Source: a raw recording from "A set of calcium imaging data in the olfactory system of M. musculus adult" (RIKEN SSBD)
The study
The authors use in vivo two-photon GCaMP imaging at several levels of the mouse olfactory system, comparing activity during nasal airflow and during odors at several dilutions. This is one recording of many, not chosen for what it shows; it may be uneventful.

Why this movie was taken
It is one trial of a concentration series that also has blank trials and acetophenone mixtures. A living, tracheotomized mouse receives a mixture containing guaiacol, 1:8100 (name and dilution inferred from the file label; proportions unknown), with artificial sniffing, one cycle per 0.6 s (inferred). GCaMP3 reports calcium in olfactory bulb mitral/tufted cells, inferred to be dendrites in glomeruli. Both panels show the same 509 x 24 µm strip. Top, gray: fluorescence, lightly smoothed. Bottom: dF/F against the mean of 48-53 s, blurred by 4 µm, detector offset not subtracted: black no change, red +30%, yellow +80%, white +150% or more, blue -25%, cyan -50%. 207 frames, 0.106 s apart, each the mean of 3 scans, cover 48.0 to 69.8 s of a 73 s recording. Odor onset, about 55 s, is inferred from other sampled trials, not recorded; the odor's end is not given. Motion and bleaching are not corrected.

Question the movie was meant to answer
Does fluorescence along the strip change around the time of this odor dilution, and if so where, when and in which direction?

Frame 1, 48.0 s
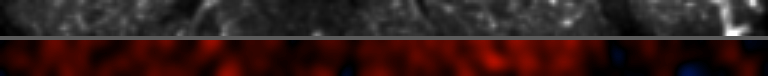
The strip probably crosses the dendritic tufts of mitral and tufted cells, the output neurons of the olfactory bulb. In the mouse, each of these cells usually sends its apical tuft into one glomerulus, where axons of sensory neurons sharing one odorant receptor release glutamate. Depolarization then lets calcium into the tuft, and GCaMP3 brightens. Periglomerular and short-axon cells restrain this input within and between glomeruli, so an odor can excite some tufts and suppress others. Airflow alone can also drive the circuit, evoking input in about half of all glomeruli in other rodent work [PMC13116878], and artificial sniffing keeps that drive rhythmic. The guaiacol mixture will test which tufts depart from this background.

About seven seconds before the inferred onset, finely mottled neuropil forms patches, likely glomeruli, parted by dark gaps that may be vessels or unlabelled tissue; a very bright process near one end may be a thick dendrite or a heavily labelled cell. Calcium signal sits slightly above its baseline mean, roughly 5-15%, across most of the neuropil, and little changed beyond the widest gap. Such a broad elevation without odor could be one phase of the sniff-driven rhythm or spontaneous network activity, though a single frame cannot exclude bleaching or movement.

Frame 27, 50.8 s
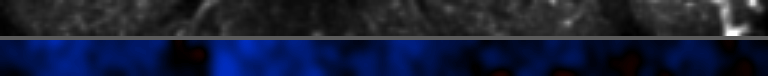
The tufts rise and fall together at the pace of the artificial sniff before the odor arrives, so this is background rather than a response. GCaMP3 signal is low near 48.4, 49.0, 49.6, 50.2 and 50.8 s and high near 48.1, 48.6, 49.3, 49.8 and 50.4 s, a cycle of about 0.6 s reaching only 5-12% either way. Each airflow pulse probably releases glutamate from mechanically sensitive sensory axons, and calcium clearance and local inhibition lower the signal before the next. The repeated recovery argues against bleaching as the cause of the earlier elevation.

The patches are not perfectly locked. The territory beside the slanting process misses the rise at 50.3-50.6 s, staying 5-9% low while its neighbors brighten, and the neuropil beyond the widest gap tends to lead by a few tens of milliseconds. The bright process hardly cycles, so a field-wide brightness change is unlikely, and no sideways shift of even 0.1 µm accompanies the sniff, though movement in depth remains possible. An odor effect must outlast or exceed these swings.

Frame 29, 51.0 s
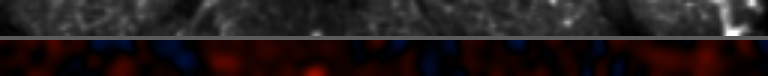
The tufts are rebounding from the trough as a group, about four seconds before the odor is expected, so this is still background. Calcium signal in the neuropil beside the thin slanting process climbs from about 12% below baseline to about 4% above it within 0.2 s, most of that in the last 0.1 s. That speed suits a fresh burst of glutamate from sensory axons, probably airflow-driven, opening calcium entry in many tufts together, and GCaMP3 can report such a rise this quickly. A small shift in depth could add to it.

The neuropil beyond the widest gap reaches baseline first, by 50.9 s, while the opposite half is still depressed. Its dip was shallower, so this need not mean earlier input. By 51.0 s weak increases are scattered among small decreases, and no patch stands out as selectively activated.

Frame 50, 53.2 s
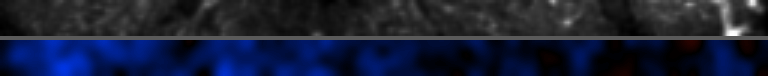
The tufts keep cycling with the artificial sniff before the odor. Calcium signal is high near 51.1, 51.7, 52.2 and 52.9 s and low near 51.4, 52.0, 52.5 and 53.2 s, mostly within 5-12% of baseline, as expected if each airflow pulse releases glutamate from mechanically sensitive sensory axons.

The glomeruli do not share each cycle equally. At 52.9 s the middle neuropil and that beyond the widest gap are raised by about 4-10%, while the far-end patch and the tufts beside the slanting process only regain baseline; at 53.2 s the far-end patch falls deepest, about 12%. Receptor-specific input or local inhibition that varies from sniff to sniff could explain this.

The bright process behaves differently. It hardly cycles but starts a slow decline, to about 8% below baseline by 53.2 s, with an opposite change at its edge. That points to slow local displacement there rather than a calcium change, while the sniff cycle in the neuropil comes without measurable sideways movement.

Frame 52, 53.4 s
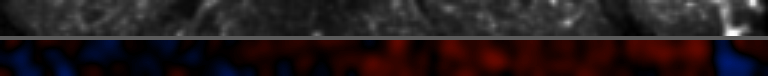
The tufts are rebounding from another trough, still more than a second before the inferred odor onset, so this is again background. Calcium signal rises by about 8-12% across most neuropil within 0.2 s, which fits the rising phase of one sniff cycle, with airflow probably triggering glutamate release from the sensory axons.

The rise is slightly staggered. Tufts on both sides of the widest gap exceed baseline by 53.3 s and then nearly level off at 6-7%, while the opposite half is still depressed. By 53.4 s the next territory along has joined them at about 5%, but the far-end patch has only climbed back to near baseline. The same order appeared in the 51.0 s rebound, so a real difference in input timing or local inhibition, of well under 0.1 s, is now more plausible.

The bright process, however, stays about 5-10% below baseline while adjoining neuropil rises, so a local displacement there is probably separate from the sniff-driven signal.

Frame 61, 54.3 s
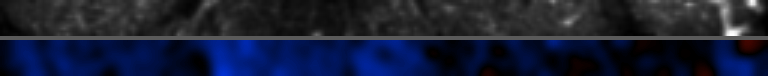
The tufts go through another full background cycle before the odor is due. Calcium signal falls to a trough at 53.7 s, recovers across most neuropil by 54.0 s and is low again at 54.3 s, continuing the 0.6 s rhythm of artificial sniffing.

The far-end patch rises only about 6% above baseline at 54.0 s, while the territory beside the slanting process stays 2-3% below it and then dips to about 11% low. That territory also missed most of the rises at 50.4 and 52.9 s, so its airflow drive appears to fail or be inhibited on some sniffs, rather than lagging in a fixed order. Neuropil beyond the widest gap again dips least.

The 5-12% falls over about 0.3 s are small enough for GCaMP3 decay between airflow-driven bursts. The bright process stays about 4-9% depressed through highs and lows while its neighboring edge stays slightly raised, pointing to a lasting small displacement.

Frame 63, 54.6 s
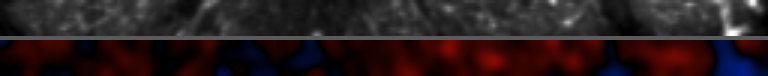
The tufts are on the rising phase of another background sniff cycle, shortly before the odor is expected. From the 54.3 s trough, calcium signal climbs to roughly 0-8% above baseline by 54.6 s. That is 0.6 s after the previous high and no larger than earlier swings, so it is probably another airflow-driven burst of glutamate, not guaiacol.

Tufts on both sides of the widest gap lead, exceeding baseline by 54.5 s while most of the opposite half is still depressed. The far-end patch catches up within the next 0.1 s, but neuropil beside the slanting process only returns to about baseline, as it did at 54.0 s. The leading side recurs, by only tens of milliseconds, so slightly earlier airflow input there is plausible. The bright process stays low throughout, still consistent with displacement.

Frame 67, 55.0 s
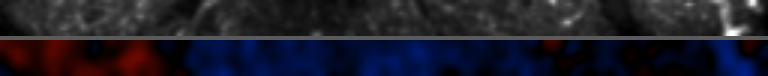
The tufts in the far-end patch have broken from the shared sniff cycle, right at the inferred odor onset. Calcium signal peaks broadly at 54.7 s and falls to a trough at 54.9 s, 0.6 s after the last one, so that much is background. Then the far-end patch jumps from about 7% below baseline to about 6% above it in 0.1 s, while most neuropil past the adjoining dark gap stays depressed and the tufts beyond the widest gap sit near baseline.

The border at the gap suggests that one glomerulus, or a small group, is receiving extra glutamate from its sensory axons. Guaiacol need not be the cause: in a blank trial of this series the same patch starts an isolated burst at 55.2 s, so it probably senses the switching of the delivery line, as a change in airflow or a trace odor. Its height here does not yet exceed earlier swings, and an odor response should persist or grow over the next sniffs.

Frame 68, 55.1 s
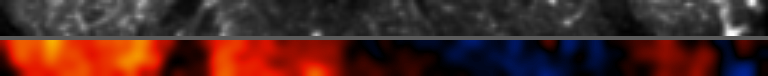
The tufts of two neighbouring territories are now strongly excited, but probably not for the same reason. In 0.1 s the far-end patch climbs to about 40% above baseline, well beyond any earlier sniff swing, yet a blank trial shows a burst of similar size there, so switching of the delivery line may be enough to drive it. Neuropil just past the slanting process goes from about 6% below baseline to nearly 30% above it; that territory has no such onset burst in the blank, so guaiacol-driven glutamate release from its sensory axons is likely. The stretches are about 100 and 85 µm wide, compatible with single glomeruli (median effective diameter about 78 µm [PMC12686850]).

The second territory stops abruptly where no dark gap is visible, with the tufts beyond it near or slightly below baseline. Structures hold their places as these patches brighten, so tilt alone is a poor explanation. Beyond the widest gap, the rise of about 12% is hardly more than an ordinary sniff. Persistence over later sniffs must still confirm an odor response.

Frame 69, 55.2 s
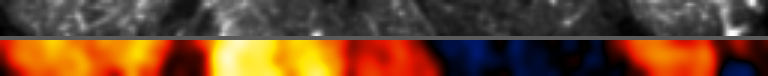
The tufts of at least four territories are now excited to different degrees, probably a mixture of guaiacol-driven input and a response to the switching of the delivery line. Calcium signal beside the slanting process jumps from nearly 30% to almost 90% above baseline in 0.1 s, overtaking the far-end patch, which started earlier but is already slowing at about 54%, the height it also reaches in a blank trial. The earliest patch is therefore the least trustworthy sign of odor.

Next to the strong territory, neuropil that was near baseline reaches about 30%, stepping down at the border as a separate, more weakly driven glomerulus would; the blank shows up to about 25% there, so odor adds little yet. Tufts beyond the widest gap reach about 44%, which has no counterpart in the blank and is too large for an ordinary sniff.

The remaining central tufts stay about 3% below baseline at the expected sniff peak. Local inhibition recruited by their active neighbours may be holding them down, but one missed rebound is weak evidence.

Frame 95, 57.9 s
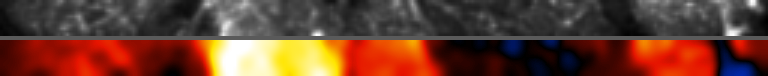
The responding tufts now follow every sniff, each territory at its own strength and phase. Those beside the slanting process average about 140% above baseline by 55.6 s, and their sniff peaks are still near 130% at 57.5 s, while the dips between deepen from about 120% to 95%. That persistence strongly supports odor-driven glutamate release, with GCaMP3's slow decay bridging the sniffs. The adjoining territory cycles between about 40 and 70%. Tufts beyond the widest gap peak near 90% at 55.6 s, then decline gradually, with sniff peaks down to about 45%, as receptor adaptation or local inhibition would produce.

The far-end burst is over by 55.6 s, but the patch then rises with each sniff, to about 20% and later 33%, peaking roughly 0.2 s after the strong territory. A blank trial has the burst without this later cycling, so here odor probably does drive these tufts, late in the sniff. In other work inhalation-linked glutamate input also differs in onset latency between glomeruli [PMC8059884].

Central tufts stay slightly low until 55.7 s, then show small sniff-locked rises that reach 10-12%, which argues against lasting lateral inhibition.

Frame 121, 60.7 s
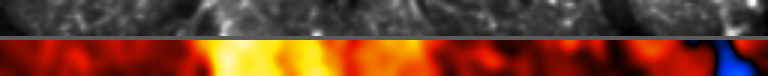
The strongly driven tufts beside the slanting process are weakening while weaker ones hold or grow. From 58 to 60.5 s their sniff peaks fall from about 128 to 109% above baseline and the dips between from about 90 to 71%. Tufts beyond the widest gap also slip, from peaks of 45 to 37%. The adjoining territory barely changes, cycling between about 35-40 and 60-65%. Central tufts do the opposite: their sniff-locked rises grow from about 13 to 22%, well above the 4-8% of most pre-odor cycles. This uneven course fits adaptation or feedback inhibition where input is strongest, and gradual recruitment where it is weak, better than a uniform loss of odor.

The far-end tufts fire once per sniff rather than in isolated bursts. Their rise is largest at 58.4 s, about 37%, and smaller each time after, down to 27% at 60.2 s, always about 0.24 s behind the strong territory. A later-arriving or slower sensory input, or early-phase inhibition that delays these tufts, could set that lag. Airflow timing alone is less likely, since before the odor they cycled together.

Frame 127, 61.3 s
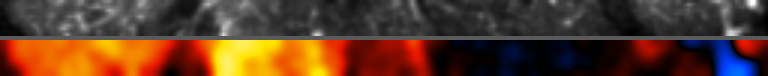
The far-end tufts burst again just as the other territories begin to fail, which probably marks the end of odor delivery. Calcium signal there rises from about 15% at 60.9 s to nearly 50% by 61.2-61.3 s, larger than its recent sniff-locked rises, while the bright strands stay in place. A blank trial shows the same patch bursting near 55.4 and 61.3 s and nowhere between, so these two bursts most likely follow the delivery line switching on and off, about 6 s apart, through airflow or a trace odor, rather than a slow rhythm of excitation and inhibition.

The strongly driven tufts still answer the 61.1 s sniff, at about 95%, less than the 109% of the sniff before. The adjoining territory rises only to about 39% and then falls to 18%, and tufts beyond the widest gap from 23 to 7%.

Central tufts, at 22% one sniff earlier, do not rebound at all. Weakly driven glomeruli should drop out first as odor thins, so falling glutamate input explains this more simply than lateral inhibition, whose recruitment by the far-end burst cannot be excluded.

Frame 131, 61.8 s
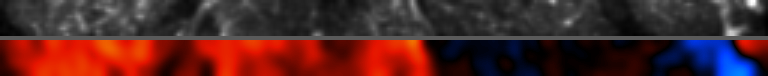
The strongly driven tufts beside the slanting process are losing their odor response and miss a sniff altogether. Their mean calcium signal falls from about 70% above baseline at 61.3 s to about 23% by 61.8 s, straight through the next expected peak, with a time constant near 0.3 s. That suits GCaMP3 decay with little fresh calcium entry. Tufts beyond the widest gap have reached baseline and central tufts lie about 5% below it, so several territories are losing input together. With the far-end burst that also occurs in a blank trial at this time, the simplest cause is that odor delivery has just ended.

The adjoining territory breaks ranks. It bottoms near 11% at 61.4 s and climbs smoothly to about 29% by 61.8 s, overtaking its once stronger neighbor. This opposite movement argues against a uniform dimming and suggests renewed excitation there as odor thins, or release from inhibition that the strong territory imposed. The far-end burst decays to about 26%, then recovers slightly to 30%, while central tufts return to baseline.

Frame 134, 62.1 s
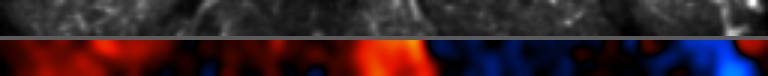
The tufts beside the slanting process have nearly fallen silent, while the adjoining territory that was once weaker is now the most active. Over 0.3 s the strong territory's calcium signal falls from about 14% above baseline to about 5%, with no rebound, continuing the 0.3 s decay expected when fresh glutamate input has stopped or is blocked. The end of odor delivery near 61 s could explain it; the next sniff will show whether the silence lasts.

The adjoining territory holds near 31-35%, so the order of response strength has reversed. It does so without the sniff cycle that marked its response a second earlier, which suggests sustained release or sustained depolarization rather than input gated by each breath. Its receptor may stay activated longer as odor clears, or it may be receiving less inhibition.

The far-end tufts fall from about 33 to 15% as their burst ends. Central tufts slip to about 4% below baseline, fitting the sniff trough. Beyond the widest gap the earlier response is gone; the lowest values lie around the bright process, where displacement is likely.

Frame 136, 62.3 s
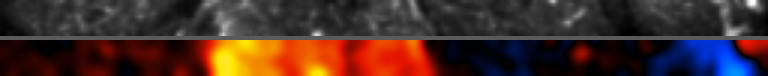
The tufts beside the slanting process fire again, so their silence was only a pause. Their mean calcium signal climbs from 5% at 62.1 s to about 20% at 62.2 s and 56% by 62.3 s, highest next to the slanting process. The rise comes on the sniff and far exceeds any pre-odor swing. The bright strands gain intensity in place, which favors calcium entry over movement.

If odor delivery ended near 61 s, this is a response to what follows the odor. The same territory falls silent and returns at about this time in one other guaiacol and two acetophenone trials, but not in a blank, so it is a repeatable after-response rather than a chance skipped sniff. Residual odor exciting receptors that had adapted to a stronger dose, or fading inhibition, could cause it. Its abrupt onset hints at recruitment among cells of one glomerulus; mitral and tufted cells are coupled by gap junctions [PMC12637039], though that role here is a guess.

The adjoining territory barely changes, at 35-37%, while the far-end tufts sink to about 6%. Central tufts stay near baseline, so the renewed drive is selective rather than airflow alone.

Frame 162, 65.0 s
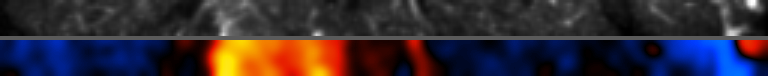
The tufts beside the slanting process answer every sniff again, though odor delivery has probably ended, while the adjoining response dies away. In the strong territory, calcium signal swings between dips of 37-54% and peaks of about 67% at 62.4 s, 81% at 63.0 s and 86% at 63.6 s, easing to 79% by 64.7 s. Such breath-locked drive suggests odor lingering in the nose or delivery line at a level this receptor still detects.

The adjoining tufts decline smoothly from about 35% to 29% at 63.2 s, 18% at 63.7 s and about 6% by 65.0 s, almost without a sniff cycle. That looks like a slowly decaying after-depolarization, or input no longer gated by breathing. The process along their outer border fades later, perhaps a separately driven dendrite, though displacement could contribute.

Tufts beyond the widest gap lie about 10% low and have almost lost the airflow cycle they showed before the odor, while central tufts still cycle normally. Suppression of airflow-driven input is therefore plausible there, more than bleaching, although a depth shift remains possible. The far-end tufts keep a weaker cycle, between about 12% below baseline and baseline.

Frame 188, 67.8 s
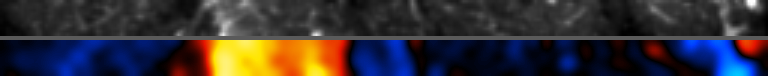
The adjoining tufts have passed from excitation into apparent suppression, while their strongly driven neighbors keep answering the sniff. The adjoining calcium signal is near baseline at 65.5-66.0 s, about 15% below it by 66.8 s, and still about 11% low at 67.8 s, when the strong tufts regain about 70%. Its sniff cycle stays far smaller than before the odor, as if airflow-driven input were reduced too. The decrease covers the whole territory, deepest along the outer process, where displacement may add to it. In other work suppression of these cells' calcium nearly always comes with reduced glutamate input [PMC8059884], so weaker release from the sensory axons is as plausible as lateral inhibition.

The strong tufts dip to about 42-51% between peaks that ease from 84% at 65.4 s to 70% at 67.8 s. With delivery probably over since about 61 s, this slow decline suggests lingering odor being cleared.

Central tufts rise weakly at 65.5-66.1 s and remain near or just below baseline at 67.8 s. Far-end tufts stay 6-15% low but still cycle, so suppression, bleaching and depth drift remain hard to separate there.

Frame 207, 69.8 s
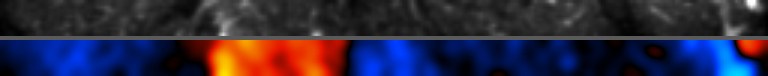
The tufts beside the slanting process still follow the sniff about 15 s after the inferred odor onset and probably 8-9 s after its end. Their calcium signal reaches about 67-70% above baseline at 67.8, 68.3, 69.0 and 69.6 s and falls to about 37% between. The peaks are steady over these last sniffs but lower than the mid-80s seen after the pause, so the drive is fading slowly. Lingering odor being cleared would do this; a lasting after-response of the circuit is an alternative.

The adjoining tufts stay about 11-20% below baseline even when central tufts rise weakly at 68.4 and 69.1 s. A sharp border separates them from their active neighbor, and their airflow cycle is much smaller than before the odor, so selective suppression or reduced input is more plausible than uniform bleaching. In other mouse work, activity after an odor often inverts the pattern seen during it [PMC13066794].

Far-end tufts almost regain baseline at 68.4 s, so bleaching alone cannot explain their low signal, yet they are 7-14% low by 69.0-69.4 s; a blank trial also ends with them about 6% low. The recording closes with one persistently excited territory and weaker suppression beside it.

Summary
In the olfactory bulb, sensory axons sharing one receptor release glutamate onto mitral and tufted cell tufts within a glomerulus, while local interneurons restrain that input. GCaMP3 reports the resulting calcium. From 48 to 54.9 s the tufts rose and fell together every 0.6 s, by about 5-12%, probably through airflow-driven input; no sideways movement accompanied the cycle. At 55.0-55.2 s at least four territories became excited. Tufts beside the slanting process averaged about 140% by 55.6 s and followed every sniff, weakening to peaks near 110% by 60.5 s. Tufts beyond the widest gap peaked near 90% and declined; the adjoining territory cycled between about 35 and 70%; central tufts built up slowly to weak sniff-locked rises of 22%. The far-end patch burst first, then fired late in each sniff, and burst again at 61.2 s. From 61.1 s the excited territories failed, the strong one falling to 5% at 62.1 s, which fits odor ending near 61 s. The strong territory then returned and followed the sniff to 69.8 s, fading slowly. The adjoining territory recovered without a sniff cycle, decayed, and sank about 15% below baseline.

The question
Mostly answered. Fluorescence clearly increases from 55.0-55.2 s in the far-end patch, beside the slanting process, in the adjoining territory and beyond the widest gap; the 54.3 and 55.2 s frames show the contrast. A blank trial separates causes. Its strong, beyond-gap and central territories show no comparable response, but its far-end patch bursts at 55.4 and 61.3 s and its adjoining territory cycles up to 25%, so those parts need no guaiacol and probably reflect switching of the delivery line or a trace odor. The far-end patch's sniff-locked activity between bursts is absent from the blank. Late decreases are weaker: the adjoining and far-end tufts lie about 10-15% low, against about 5-6% in the blank, and changes around the bright process probably reflect slow displacement. In a 1:900 guaiacol trial central tufts exceed 100%, suggesting concentration dependence, but single trials without recorded odor timing cannot prove it.

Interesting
1. The strong territory falls almost to baseline at 62.1 s, then reaches 56% by 62.3 s and follows the sniff for at least 7 s. The same pause and return occur in a 1:900 guaiacol trial and two acetophenone trials, not in the blank, so I am confident of the event. Lingering odor acting on receptors recovering from adaptation, or fading inhibition, are guesses. Recorded odor and airflow, with sensory axons and tufts imaged together, would separate them.

2. During odor the territories fire at different sniff phases: the far-end tufts peak about 0.24 s after the strong territory, though both cycled together before. The lag is clear, its cause is not. Imaging glutamate in the same glomeruli, with and without GABA blockers, would show whether late input or early inhibition sets it.

3. After odor, the adjoining tufts and those beyond the widest gap lose most of their airflow cycle, while central tufts keep theirs. Beyond the gap, the same loss follows excitation in a 1:900 guaiacol trial but is absent in the blank and in a 1:900 acetophenone trial that did not excite those tufts during odor. Selective after-suppression is plausible with moderate confidence; a depth shift could contribute. Motion-corrected imaging with a calcium-insensitive marker and silencing of periglomerular or short-axon cells would test it.

